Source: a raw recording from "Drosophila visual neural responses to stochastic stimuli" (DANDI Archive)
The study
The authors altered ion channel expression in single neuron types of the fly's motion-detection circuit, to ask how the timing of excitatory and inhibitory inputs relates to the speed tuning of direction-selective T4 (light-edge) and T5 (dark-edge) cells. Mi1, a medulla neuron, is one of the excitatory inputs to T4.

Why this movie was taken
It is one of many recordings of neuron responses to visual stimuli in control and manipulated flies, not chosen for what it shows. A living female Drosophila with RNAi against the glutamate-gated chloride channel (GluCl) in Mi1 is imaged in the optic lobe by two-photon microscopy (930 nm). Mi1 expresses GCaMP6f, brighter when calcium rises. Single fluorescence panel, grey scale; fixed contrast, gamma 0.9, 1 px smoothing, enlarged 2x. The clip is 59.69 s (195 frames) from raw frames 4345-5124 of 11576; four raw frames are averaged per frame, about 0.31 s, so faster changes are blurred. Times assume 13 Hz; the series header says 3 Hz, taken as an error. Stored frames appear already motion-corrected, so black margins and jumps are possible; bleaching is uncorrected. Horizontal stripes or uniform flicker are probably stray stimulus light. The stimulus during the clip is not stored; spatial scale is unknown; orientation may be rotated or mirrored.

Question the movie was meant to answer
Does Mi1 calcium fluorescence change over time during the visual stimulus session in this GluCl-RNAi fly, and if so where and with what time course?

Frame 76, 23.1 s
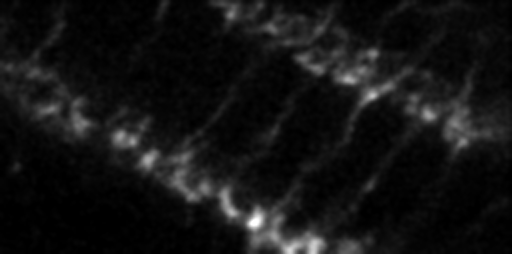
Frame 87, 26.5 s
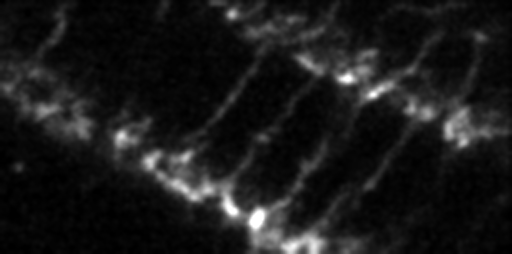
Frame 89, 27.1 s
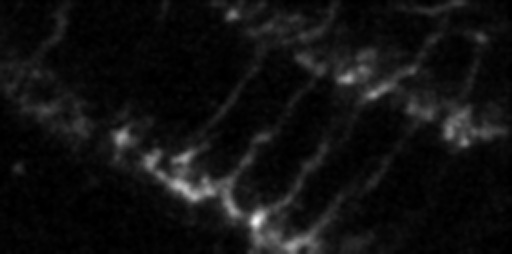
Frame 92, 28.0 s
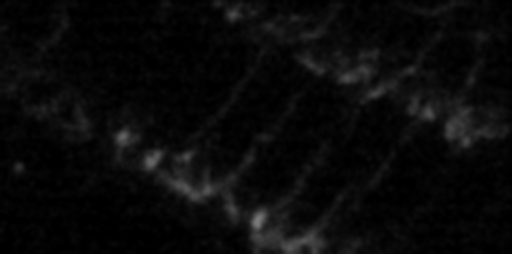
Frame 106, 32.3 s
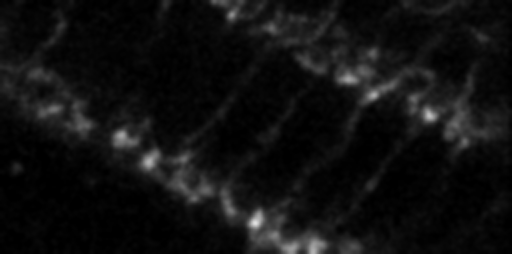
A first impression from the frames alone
The tissue seems to alternate between two focal positions in step with the calcium cycle from the third cycle on. In the close-ups one central terminal has a ring or hooked outline with a doubled neurite at 23.1-23.7, 33.8-35.7, 44.3 and 52.6-56.0 s, all within high-calcium periods. It shows a flatter outline with a different continuous neurite at 26.5-28.0, 36.9-37.2 and 47.7-48.0 s. The outline is steady from 2.2 to 7.1 s, so the locking develops later. Inference: the fly may move (leg, proboscis, head or retinal muscles, or a change in internal pressure) during each stimulus period, displacing the optic lobe. That would be a stimulus-linked behaviour visible in a recording not designed for it, and a confound that cycle averaging would not remove.

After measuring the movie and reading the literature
Fly brain slice shifts with the calcium rhythm
In one minute of one fly, four of six ten-second calcium cycles come with a repeated change in the visible shape of nerve endings, and in three of those four a nearby spot that ignores calcium moves too, so the imaged tissue probably shifts slightly; the cause is unknown.

What cannot be tested comes first: there is no structural channel, z-stack, stimulus log or camera, so depth, stimulus locking and cause stay open. None of five other movies shows the effect clearly, though only one has a comparable rhythm.

The fly's Mi1 neurons brighten about every 10 s. The first reader saw a terminal look like a ring early and a flat bar late in each bright period, and proposed tissue movement.

The shape change is real in four of six cycles. With templates taken only from other cycles, early and late parts of cycles 3-6 score apart, and cycles 1 and 2 do not; calcium is similar early and late. The fine map of change repeats among cycles 3-6 (r 0.70-0.81) and is unrelated in cycle 1. Letting crops shift freely does not remove it (r 0.97).

Movement is the better explanation, with limits. A spot whose brightness ignores calcium (r -0.14) shifts about 1.8-2.8 displayed px from early to late in cycles 3, 4 and 5, but only 0.50 (se 0.37) in cycle 6. It shifts similarly against distant patches, so whole-frame registration error is not enough; against nearby patch t2 it does not move, as expected if that side of the tissue moves together. Shape differences in dim and bright frames resemble each other (r 0.47); a null that keeps time structure gives 0.011-0.031, weaker than the random-frame test first suggested. Neurite segments that appear and vanish suggest a depth or tilt component, an inference.

Against this: dim frames just after the fall are flat-like, as slow calcium decay would also give; in 15982277 a fine pattern repeats with phase without detected motion; clear calcium differences between terminal groups exist. Selective calcium alone keeps about 20%.

Two corrections: the score is graded rather than two positions, and it leads calcium by up to 1.6 s. Locking follows a lasting step near 17 s. Frame averaging, smoothing and display scaling cannot create states lasting seconds, but the clip is 780 of 11576 raw frames.

Retinal muscles track visual motion in head-fixed Drosophila and could displace the lobe; this is untested, as are proboscis, legs, pressure and a free-running rhythm. The nearest opened paper shows z-motion mimicking synaptic signals in mouse cortex; left as new is this single-fly example. The source paper could not be read. Practical reading: single terminals or neurites here may mix movement with calcium.

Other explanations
1) Selective calcium only: different branches or overlapping cells active early, late and during decay. For: coarse differences between terminal groups; in 15982277 a fine pattern repeats without detected motion; post-fall dim frames are flat-like like the late bright frames, as slow decay of the same branches would give. Against: the calcium-independent spot moves (3 of 4 cycles), and low- and high-calcium maps agree (frac 0.011-0.031). About 20% as the whole explanation; certainly contributes.
2) Registration error driven by brightness pattern: for, the spot moves with nearby t2 (relative r -0.05) and several patches share its shift. Against: the shape score tolerates shifts (r 0.97), and the spot moves relative to m1, m4 and m3. About 5% as the whole.
3) Movement real but free-running (respiration, pressure, rig, drift). For: absent in cycle 1, 17 s step, switches leading calcium. Against: four successive cycles keep phase. About 20-25%.
4) Retinal-muscle, proboscis, leg or head movement, or thermal/mechanical coupling: cannot be separated here.

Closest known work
Nearest: PMC7318612 (passages opened): mouse visual cortex, two-photon SyGCaMP6f; micron z-shifts during locomotion mimic synaptic activity, grating periods marked. Same: axial motion not fixed by xy registration. Differs: mouse, locomotion-linked, measured with a structural channel.
PMC10103069 (passages opened): Drosophila retinal muscles track visual motion in head-fixed flies; in houseflies the muscle attaches to a ridge around the retina and part of the optic lobes. Same: a visually driven movement that could displace the optic lobe. Differs: passages read do not report medulla displacement.
PMC12214772 (passages opened): larval Drosophila brain rotation and deformation corrupt two-photon signals; red channel corrects.
Not opened: PMC9518861, PMC8894348 and PMC5584993.
Left as new: only this example, a repeated shift in phase with the Mi1 calcium cycle in one adult fly.

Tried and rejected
Registration margins as a motion trace: at 17-23, 28-32, 40, 54-56 and 57-60 s, but unrelated to the score (r -0.01) and not significantly to calcium (p 0.44). Spot brightness as a focus gauge: no relation to calcium, no depth reading. Two-state clustering: graded. Random-frame null for the low/high map: too lenient, replaced by circular and time-reversed nulls. Blob in 15982277 as marker: its brightness follows calcium (r 0.81). PC1 checkerboards in 15982277 and the control: mainly coarse calcium differences.
Data handling: averaging four raw frames and smoothing can blur motion or superimpose two positions within 0.31 s, but cannot give states lasting seconds (median frame-to-frame score change 0.016 against a range of 0.157). Display scaling is fixed and scores are intensity-normalised; saturation is at most 0.18% of pixels. Stored registration could add rigid shifts but not the shift-tolerant result. The clip is 780 of 11576 raw frames, so how common this is in the session is unknown.

